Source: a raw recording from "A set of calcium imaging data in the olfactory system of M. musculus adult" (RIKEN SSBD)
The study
The authors use in vivo two-photon GCaMP imaging at several stages of the adult mouse olfactory system (sensory neuron cell bodies, their axon terminals in glomeruli, mitral/tufted cells) to compare activity during nasal airflow and during odors at several dilutions.

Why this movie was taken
It is one recording of that collection, from the olfactory bulb of a living, tracheotomized mouse. GCaMP3 (brighter when calcium rises) is in mitral/tufted cells, inferred to be dendrites in glomeruli; no structure is labelled. The odor is acetophenone 1:100 (inferred from the file label) for 12 s, with artificial sniffing, one cycle per 0.6 s (inferred). Stimulus times are not recorded; onset at about 55 s is inferred from other sampled trials, so the end would be about 67 s. Both panels show the same 366 x 24 µm strip. Top: fluorescence, gray. Bottom: dF/F against 48-53 s, blurred 4 µm: black no change, red +30%, yellow +80%, white +150% or more, blue -25%, cyan -50%. 276 frames, 0.101 s apart, each the mean of 3 scans, cover 48.0-75.8 s of 81 s. Motion and bleaching are uncorrected; detector offset is not subtracted.

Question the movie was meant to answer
Does the signal change around the odor period or with the sniff cycle, and if so where, when and in which direction?

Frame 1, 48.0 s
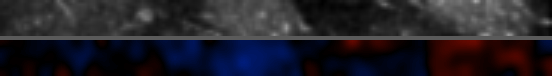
The filmed tissue is probably the glomerular layer of the olfactory bulb, where mitral and tufted cells spread their apical dendritic tufts. In the mouse, each glomerulus gathers axons of sensory neurons expressing one odorant receptor. Those axons release glutamate onto the tufts, while periglomerular and short-axon cells inhibit within and between glomeruli. Calcium entering active dendrites brightens GCaMP3, whose slow decay should partly smooth a 0.6 s sniff. Because the mouse is tracheotomized, artificial sniffing sets nasal airflow, which in other work can itself excite sensory neurons mechanically. The experiment asks how acetophenone changes any such airflow-driven activity.

At 48.0 s, about 7 s before the inferred odor onset, the dendrites are in their pre-odor state. Two bright, grainy neuropil patches separated by a dark gap are probably two glomeruli; a dimmer patch beyond them may be a third, and the small bright spots could be dendrites in cross-section or small somata. The brightest patch sits modestly above its 48–53 s mean while its neighbour across the gap sits modestly below it. This patchwise difference suggests that glomeruli fluctuate separately before odor, perhaps at different sniff phases, but one frame cannot separate rhythm from spontaneous activity, slow drift or motion.

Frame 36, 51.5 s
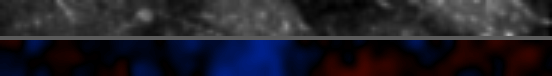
Still before the inferred odor onset, the mitral/tufted dendrites of the middle glomerulus carry irregular calcium fluctuations, while those of the brighter glomerulus across the gap already follow a steady rhythm. GCaMP3 in the middle tuft rises from about 8% below its mean at 48.0 s to 10–15% above it by 48.3–48.7 s, returns close to the mean, climbs to about 20% above it near 50.5 s and is about 10% low again by 51.5 s, with no lasting trend. The brighter tuft instead crests near 48.5, 49.1, 49.7, 50.3, 50.9 and 51.5 s, one sniff apart, with swings of roughly 10%. The dim patch makes still smaller crests 0.1–0.2 s after most of these. Because fine dendrites hold their positions while whole tufts dim and brighten, sideways motion is an unlikely cause; local axial motion remains possible.

The rhythm fits airflow alone pacing sensory input before any odor; in other work, airflow drives sensory axons in about half of glomeruli, to differing degrees [PMC13116878]. The middle tuft's slower, larger swings are shared across the tuft, so they probably reflect common sensory input or synchronized firing, but they do not follow each sniff.

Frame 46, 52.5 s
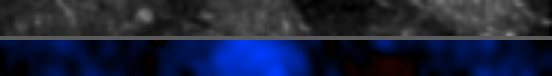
The three groups of mitral/tufted dendrites show brief calcium rises in sequence, still before the inferred odor. GCaMP3 in the middle glomerulus recovers to its mean by 51.7 s while the dim patch crests about 6% above its own, some 0.2 s after the brighter glomerulus's 51.5 s crest. The brighter glomerulus then crests again near 52.1 s, about 15% above its mean, and is below it by 52.5 s. That crest falls on its 0.6 s beat but is its strongest so far, so the sniff probably sets the timing of its drive while the strength varies from cycle to cycle.

The middle tuft's quick recovery and slower fall, over about 0.8 s to roughly 20% below its mean, resemble a short burst of dendritic activity followed by calcium clearance and slow indicator decay. Because that mean includes active moments, the low probably marks a pause in input or firing; inhibition by periglomerular cells could contribute but is not shown. A strict 0.6 s rhythm should have lifted this tuft again near 52.3 s, yet it kept dimming, so airflow, if it drives these rises, does not do so equally every cycle.

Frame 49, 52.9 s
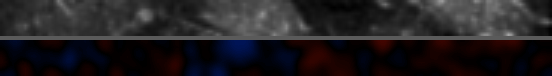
Calcium re-enters the mitral/tufted dendrites of the middle glomerulus, ending the pause that bottomed out near 52.5 s. Its GCaMP3 signal climbs steadily across almost the whole tuft, from about 20% below its mean to nearly the mean by 52.9 s, with one patch lagging. The rise indicates calcium entry outpacing clearance, probably because sensory glutamate or synchronized firing has resumed; relief from inhibition could also contribute. The inferred odor is still about 2 s away.

The brighter glomerulus recovers sooner, moving above its mean by 52.7 s, cresting near 52.8 s and easing while the middle tuft still rises. In the previous burst the middle tuft led, so a fixed delay between these two glomeruli looks unlikely. The brighter one's crest keeps to its 0.6 s series, whereas the middle tuft needed over 1 s to recover. Airflow therefore probably paces the brighter tuft on each cycle, while the middle tuft follows the sniff only loosely or answers to another drive.

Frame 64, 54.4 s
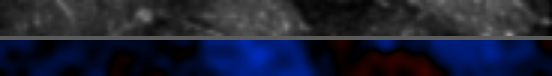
Calcium in the middle glomerulus's mitral/tufted dendrites completes another rise and fall, still before the inferred odor. GCaMP3 passes its mean by 53.4 s, peaks across the whole tuft at roughly 10% above it near 53.9 s, then drops to roughly 10% below by 54.4 s. This fast, tuft-wide fall suggests that shared drive stopped abruptly and clearance took over; periglomerular inhibition may have helped, but local axial motion is not excluded.

The brighter glomerulus crests again near 53.4 s, one sniff after its 52.8 s crest, but is about 10% below its mean by 53.7 s and manages only a small shoulder near 53.9 s, just as its neighbour peaks. It thus nearly misses a cycle without losing its beat, which favours separate inputs over a common brightness change and shows airflow drive waxing and waning within one glomerulus. Both tufts end low together, so any odor response would start from a trough, and a return to the mean alone would not show one.

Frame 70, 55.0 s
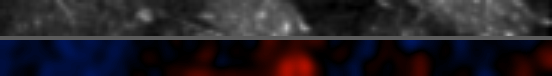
Calcium suddenly enters the middle glomerulus's mitral/tufted dendrites at 55.0 s, close to the inferred odor onset. Their GCaMP3 signal stays roughly 10% below its mean through 54.9 s, then within about 0.1 s most of the tuft returns to slightly above the mean, while dendrites bordering the dark gap reach roughly 15–25% above it. Such a jump suggests a synchronous volley of sensory glutamate or firing, strongest or earliest in those edge dendrites. The bright spots keep their places, which argues against sideways motion. This could be the first acetophenone-driven sniff, but earlier airflow-period bursts rose too, so only a sustained or larger rise would distinguish them.

The brighter glomerulus recovers to about its mean near 54.6 s, dips by 54.9 s and is near the mean again at 55.0 s, while the dim patch beside the middle tuft ends slightly low. The weak 54.6 s crest comes two sniffs after 53.4 s, with only the faint 53.9 s shoulder between, so the beat has continued at low strength.

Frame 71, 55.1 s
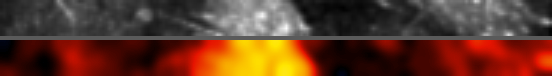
The middle glomerulus's mitral/tufted dendrites now fire or receive input together, far more strongly than in any earlier burst. GCaMP3 climbs from near its mean to roughly 60–85% above it across almost the whole tuft within 0.1 s, stopping sharply at the dark gap. Its size and timing favour the first acetophenone-driven sniff over another airflow burst, though onset is only inferred. The edge dendrites that led at 55.0 s are now joined by the rest, so the volley probably recruited the tuft almost synchronously through sensory glutamate, perhaps aided by dendritic spikes and coupling among sister cells.

The dim patch rises only about 10%, whereas the glomerulus across the gap gains about 20%, already more than any of its earlier crests, and a small bright structure at its far edge gains about 30–45%. These could be airflow beats strengthened by odor, but the strongest drive is so far specific to the middle tuft. A round body beside that tuft keeps its brightness through the jump, which argues against a focus shift as its cause.

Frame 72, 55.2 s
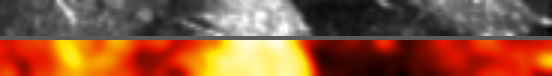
The dim patch's dendrites now join the response, about 0.1 s behind the middle glomerulus. GCaMP3 there goes from little change to roughly 30–50% above its mean, reaching about 80% along one process, so my view that strong drive was confined to one glomerulus was too narrow. A weaker rise separates the two regions, which favours a second, slightly later or weaker sensory input over calcium spreading outward from the middle tuft. The breadth of the rise argues for real calcium entry, although axial motion could exaggerate the sharpened process, and a dim baseline inflates percentages.

The middle tuft keeps gaining calcium, to roughly 100–140% above its mean, so entry still outpaces clearance after 0.2 s. The glomerulus across the gap stays mostly 10–30% up, apart from a small bright structure at its far edge. This graded recruitment fits receptors with different acetophenone sensitivity, but persistence over further sniffs remains the test.

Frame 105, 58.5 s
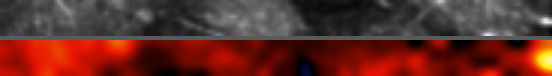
The middle glomerulus's mitral/tufted dendrites give a strong but transient odor-period response, while the brighter glomerulus begins a train of sniff-timed volleys. GCaMP3 in the middle tuft passes 150% above its mean by 55.7 s, stays near the display limit at 56.3 s, then falls, with small sniff-paced bumps, to roughly 70–80% by 57.4 s and 10–20% by 58.5 s. Lasting about 3 s, it outlives any earlier burst, supporting an acetophenone response. Its calcium entry has probably waned through receptor adaptation, reduced transmitter release or periglomerular inhibition.

The brighter glomerulus crests at about 55.2, 55.8, 56.4, 57.0, 57.6 and 58.1 s, reaching 30–40% and falling to 12–25% between, so its 58.5 s low is a trough. The beat matches the pre-odor one but is more than twice as large, as if odor strengthened an airflow-paced input. The dim patch pulses too: about 100% at 55.4 s, then shrinking crests at 56.0, 56.6 and 57.1 s, a partial recovery at 57.8 s and about 30% by 58.5 s, each crest slightly after the brighter tuft's. The far-edge structure climbs over about 0.8 s to well above its neighbour, its core beyond 100%, and ripples on the same beat. It probably belongs to a more strongly driven cell or glomerulus paced by the same sniff.

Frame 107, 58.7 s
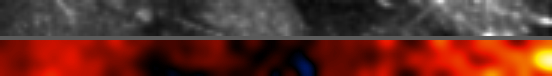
Calcium re-enters the mitral/tufted dendrites of the brighter glomerulus across the gap while the other two tufts are still clearing theirs. GCaMP3 there climbs from roughly 12% to 35% above its mean in 0.2 s, across most of the tuft and with its processes staying in place, which favours a fresh volley of sensory glutamate or firing over sideways motion. The rise comes about 0.6 s after the 58.1 s crest, so it is the next volley of the sniff-timed train.

The middle tuft meanwhile slips to about its mean, and the dim patch eases from about 30% to 20% above its own. These opposite directions argue against a common brightness change and suggest that each glomerulus has its own timing. The brighter tuft's volleys keep their size while the middle tuft's large response fades, so odor still reaches the epithelium and the fade is probably local to that glomerulus or its receptor.

The far-edge structure starts to rise with the adjoining tuft, from an already much higher level, which fits a stronger response carried on the same sniff.

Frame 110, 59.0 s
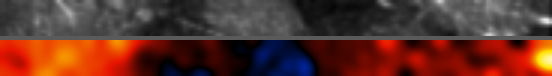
Calcium re-enters the dim patch's mitral/tufted dendrites just as the burst in the brighter glomerulus across the gap ends. GCaMP3 in the dim patch climbs steadily from about 20–30% to 40–50% above its mean over 0.3 s, with its processes holding their places. This favours a fresh sensory volley, and shows that the patch still responds after the middle tuft's large response has faded.

The brighter glomerulus crests near 58.8 s at almost 40% and then falls quickly to below 20% by 59.0 s, one more brief, sniff-timed burst in its train. The dim patch's crest follows by about 0.2 s, so the same inhalation probably reaches the two glomeruli's dendrites at different moments.

The middle tuft slips just below its mean, and only the dendrites beside the dark gap, which also led the rise at 55.0 s, reach 10–15% below. Inhibition or adapted input could explain this, but deeper troughs occurred before odor, so it does not yet demonstrate odor-evoked suppression. The far-edge structure crests just after the brighter tuft and stays high.

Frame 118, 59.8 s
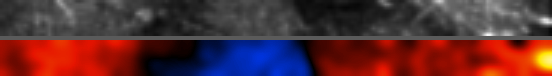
The mitral/tufted dendrites of the brighter glomerulus and the dim patch keep cycling at the sniff period, while the middle tuft falls silent. GCaMP3 in the brighter glomerulus jumps from about 13% to nearly 40% above its mean by 59.3–59.4 s and is low again by 59.7 s. This crest comes about 0.6 s after the one near 58.8 s, and a rise at 59.8 s begins the next. The dim patch crests at 59.0 and again near 59.5 s, about 0.1–0.2 s behind. The repeated lag, already present in its earlier odor-period crests, suggests that both follow the sniff at different phases, perhaps through differences in receptor kinetics, airflow access or local inhibition.

The middle tuft sinks steadily across its width to about 18% below its mean, without a crest in either cycle. Adapted input or periglomerular inhibition could explain this, but the trough only matches its deepest before odor, so its duration will matter more than its depth.

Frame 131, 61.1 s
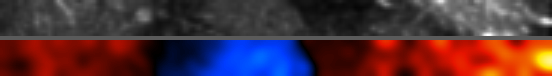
The brighter glomerulus keeps following the artificial sniff cycle, while the middle one settles into prolonged suppression. GCaMP3 in the brighter glomerulus crests at roughly 35–40% above its mean near 60.0, 60.5 and 61.1 s, falling to 10–18% between crests. The regular spacing and nearly constant height show sniff locking with little adaptation. Each inhalation probably brings a fresh sensory volley, with much of the calcium cleared before the next.

The dim patch pulses as well, between about 20% and 32%, cresting near 60.1 and 60.7–60.8 s, 0.1–0.2 s after the brighter tuft, then eases to about 15%. Its height declines while its timing holds, so its input probably adapts without losing the beat.

The middle tuft sinks to about 26% below its mean, deeper and longer (about 2 s) than any pre-odor pause seen. This favours odor-period suppression: adapted input or inhibition probably abolishes even its earlier bursts. In other work, suppressed calcium in mitral/tufted cells was nearly always matched by reduced glutamate input, with little sign of direct inhibition [PMC8059884], which makes lost sensory input the likelier cause. Its neighbours stay elevated, arguing against bleaching, though local axial drift remains possible.

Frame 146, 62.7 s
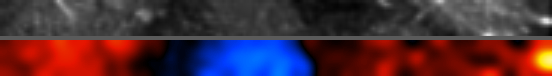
The middle glomerulus's mitral/tufted dendrites stay quiet while both neighbours keep following the sniff. Their GCaMP3 signal holds about 25–28% below its mean without a crest in any cycle, extending suppression to about 3.5 s. That it stays flat rather than sinking further suggests calcium has neared a resting floor as its earlier bursts are lost, although periglomerular inhibition, adapted sensory input and slow axial drift remain possible causes.

The brighter glomerulus falls from its 61.1 s crest to a trough near 61.5 s, crests fully again near 61.7 s (about 37%) and 62.3 s (about 42%), and is down to about 13% by 62.7 s. No cycle is missed, again implying brief volleys followed by fast clearance.

The dim patch crests near 61.3, 61.9 and 62.4–62.5 s, reaching about 20–33%, with lows near 61.1, 61.6 and 62.2 s. It therefore also cycles at about 0.6 s, still 0.1–0.2 s behind its neighbour. Offset phases in neighbouring tufts argue against a shared brightness artefact.

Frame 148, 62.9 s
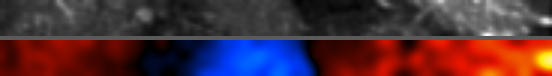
The brighter glomerulus's mitral/tufted dendrites receive the next sniff-timed volley, while the dim patch clears calcium from its own. GCaMP3 in the brighter tuft is at a trough, only about 13% above its mean, at 62.7–62.8 s, then jumps to about 25–45% within 0.1 s across nearly the whole tuft, its processes holding their places. Such an abrupt, tuft-wide onset favours synchronous glutamate release from sensory axons, perhaps boosted by dendritic spikes. It comes about 0.5–0.6 s after the 62.3 s crest, extending the sniff-locked series.

The dim patch falls from about 25% to 14% as its neighbour rises, so both glomeruli seem paced by the same sniff but driven at different moments within it.

The middle tuft stays about 26% below its mean with no crest, so its suppression persists through another volley next door. The far-edge structure, its core still above 100%, is only starting to lift from its own trough, slightly later than the adjoining jump. It thus shares the beat with a short delay, as a more strongly driven unit on the same sniff would.

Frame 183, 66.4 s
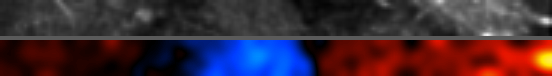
The brighter glomerulus's mitral/tufted dendrites keep following every sniff without losing drive. GCaMP3 there crests at about 37–43% above its mean near 63.0, 63.6, 64.2, 64.8, 65.4 and 66.0 s, with troughs of 10–18% between, and is rising toward the next crest at 66.4 s. Constant height over about 11 s of odor suggests that its sensory input adapts little, unlike the other two glomeruli.

The dim patch's dendrites do lose drive: their crests, near 63.1, 63.7, 64.4, 64.9, 65.5 and 66.1 s, mostly reach only 10–22%, against about 33% near 62.4 s. They still trail the brighter tuft by about 0.1–0.2 s, so input weakens while its timing holds. Adaptation of sensory input or inhibition could explain this.

The middle tuft remains 26–29% below its mean without a single burst, so suppression now spans about 7 s. The far-edge structure keeps its sniff ripple while declining slowly, as partial adaptation would produce.

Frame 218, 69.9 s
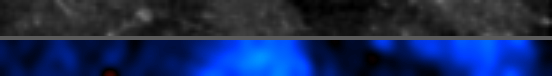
The odor-period drive ends, and the brighter glomerulus's mitral/tufted dendrites clear their calcium and fall nearly quiet. After a last full crest near 66.5–66.6 s (about 37% above its mean), their GCaMP3 signal drops to near the mean at 67.0 s and about 17% below by 67.5 s, then stays 20–25% low with only faint sniff-spaced ripples. The crest due near 67.2 s is absent. The far-edge structure reaches its mean by 68.1 s, and the dim patch, after a last crest near 66.8 s, slips to about 6% below its own. The timing fits the inferred odor end near 67 s. Because faint ripples persist, airflow has probably not stopped; lost odor input with lingering adaptation or inhibition could leave this tuft below baseline.

Dendrites flanking the dark gap on the brighter glomerulus's side, already raised by roughly 13%, instead climb to about 24% near 67.5 s, with small parts near 40%, and fade by 69 s. They probably belong to a separate unit with an offset response or release from inhibition. Such OFF responses occur in other work in juxtaglomerular neurons [PMC3578271]. Fine processes stay in place, arguing against sideways motion.

The middle tuft sits about 30% low, so its suppression outlasts the inferred odor.

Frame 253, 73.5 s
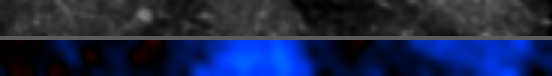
The brighter glomerulus's mitral/tufted dendrites begin to regain small sniff-timed calcium volleys within about 3 s of the inferred odor end. GCaMP3 there lifts from about 25% below its mean at 69.8 s to crests near 70.1, 70.6, 71.2, 71.8, 72.4 and 73.0 s, about 0.6 s apart. These crests rise from about 15% to 10% below the mean, and the troughs between them lie mostly 15–21% below. Airflow thus still paces this tuft without odor, as before odor, while its slowly rising floor fits recovery from adaptation or inhibition left by the long exposure.

The middle tuft shows no such return: it holds about 28–31% below its mean, nearly flat and without a clear beat. Before odor it carried large irregular swings, so its drive has not returned. Because its neighbour's beat shows that air still flows, lingering adaptation or inhibition specific to this glomerulus is likelier than stopped airflow. The flat level suggests calcium near a resting floor and argues against ongoing bleaching, though a lasting focus offset is not excluded. The dim patch stays 4–8% below its mean, with at most faint ripples and no rebound.

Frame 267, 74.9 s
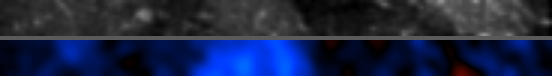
The brighter glomerulus's mitral/tufted dendrites continue their slow recovery, each sniff adding a small calcium volley, about 7 s after the inferred odor end. GCaMP3 there is about 15–17% below its mean near 73.5 s, then crests at about 10% below near 73.8 s, 6% below near 74.3 s and 5% below at 74.9 s, dipping to about 15% below between. At the last crest small dendrites on the flank facing the gap exceed their mean by about 10%. Crests one sniff apart and rising in height suggest airflow-paced sensory input regaining strength.

The middle tuft, about 28–30% below its mean until 74.6 s, now lifts slightly to about 25% below. The lift appears mainly in its centre, where small bright dendrites that had faded become visible again. This is the first hint that its suppression is easing, although a slight focus change cannot be ruled out over so few samples. If real, it favours lingering adaptation or inhibition specific to that glomerulus over a permanent loss of signal. The dim patch slips only a few percent, within flicker.

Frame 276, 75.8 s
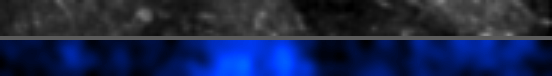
The brighter glomerulus's mitral/tufted dendrites receive another weak, sniff-timed volley, so airflow very probably still drives them about 8 s after the inferred odor end. Their GCaMP3 signal falls from about 5% below its mean at 74.9 s to about 12% below by 75.3 s, returns almost to the mean at 75.5 s and drops to about 12% below by 75.8 s. This crest comes 0.6 s after the last and is the highest since odor, with small dendrites on the gap side about 10–15% above their mean. The quick return followed by decline fits brief calcium entry and clearance on a slowly recovering baseline.

The middle tuft continues its slight recovery, from about 25% to 21% below its mean at 75.3 s, and ends near 25% below. The same central dendrites brighten while fine structures elsewhere hold their places, so its long suppression is probably beginning to lift, without yet a clear burst or beat. Its neighbour's volleys make stopped airflow an unlikely cause of the suppression, leaving glomerulus-specific adaptation or inhibition as the likelier explanations. The dim patch remains about 6% below its mean, without a clear rhythm. Odor thus left these glomeruli in different states, with no full recovery by the last sample.

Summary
Sensory axons excite mitral/tufted dendrites within glomeruli, local interneurons inhibit them, and GCaMP3 reports the resulting dendritic calcium. The glomerular identities here are inferred. Before the inferred odor (48–55 s), the brighter tuft and, weakly, the dim patch already pulsed every 0.6 s, while the middle tuft swung irregularly by 10–20%. At 55.0–55.2 s calcium surged in the middle tuft, with the dim patch following about 0.1 s later. The middle tuft exceeded 150% above its mean by 55.7 s, faded by 58.5 s, and stayed about 25–30% below from roughly 61 s to 74.5 s, lifting slightly at the end. The dim patch peaked near 100% and declined in shrinking sniff-timed pulses. The brighter tuft gave about 20 consecutive bursts, 0.6 s apart and nearly constant in height, from 55.2 to 66.6 s, fell 20–25% below its mean, and regained small bursts from about 70 s. Shared odor and airflow thus produced different outputs, probably through different receptor sensitivity and adaptation, with inhibition possibly contributing.

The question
Yes to both, although the causes remain inferred. Around the odor period the signal rises at 55.0–55.2 s in the middle tuft, dim patch, brighter tuft and far-edge structure; the middle tuft then falls below its mean from about 59 s while its neighbours stay raised, and they fall after about 66.6 s. Sniff-period cycling is clear in the brighter tuft before, during and after odor (swing amplitude about 5%, 13% and 4%), and during odor in the far-edge structure and dim patch. The middle tuft shows it only weakly, on its large response. Three other trials of the same field show the same sequence, fine processes shift by less than 1 µm, and a round body beside the middle tuft stays within about 6% of its baseline after the first seconds of odor. Random focus drift is therefore an unlikely cause, though small axial effects on amplitude remain possible. Without recorded odor or sniff times, absolute phases are unknown.

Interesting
1. The middle tuft's strong response gives way to suppression that outlasts the inferred odor by about 7–8 s, just beginning to ease at the end. I am confident of the decrease, which recurs in the other trials, and less sure of its cause. In other work, suppressed mitral/tufted calcium nearly always matched reduced glutamate input [PMC8059884], which favours silenced sensory input over local inhibition. Imaging axon terminals and tufts together, with a calcium-insensitive reference dye and local GABA blockade, would test this.

2. The dim patch crests about 0.17 s after the brighter tuft during odor, over a quarter of a sniff, and about 0.13 s after it before odor. The lag is stable over many cycles. In other work, odor onset latencies in juxtaglomerular cells depend on the glomerulus and spread over about 150 ms [PMC6397951]. Timing within a sniff could therefore carry information, with airflow alone setting much of it. Faster imaging with recorded airflow and several odors would show how far odor shifts the phase.

3. Dendrites between the dark gap and the brighter tuft, raised about 13% during odor, climb to about 24% near 67.5 s as neighbouring signals fall. The bump recurs in the three other trials, so it is probably an offset response or release from inhibition. I am moderately sure of the event and unsure of the cell involved. Varying odor duration and imaging a volume would show whether it follows odor end and which glomerulus owns it.

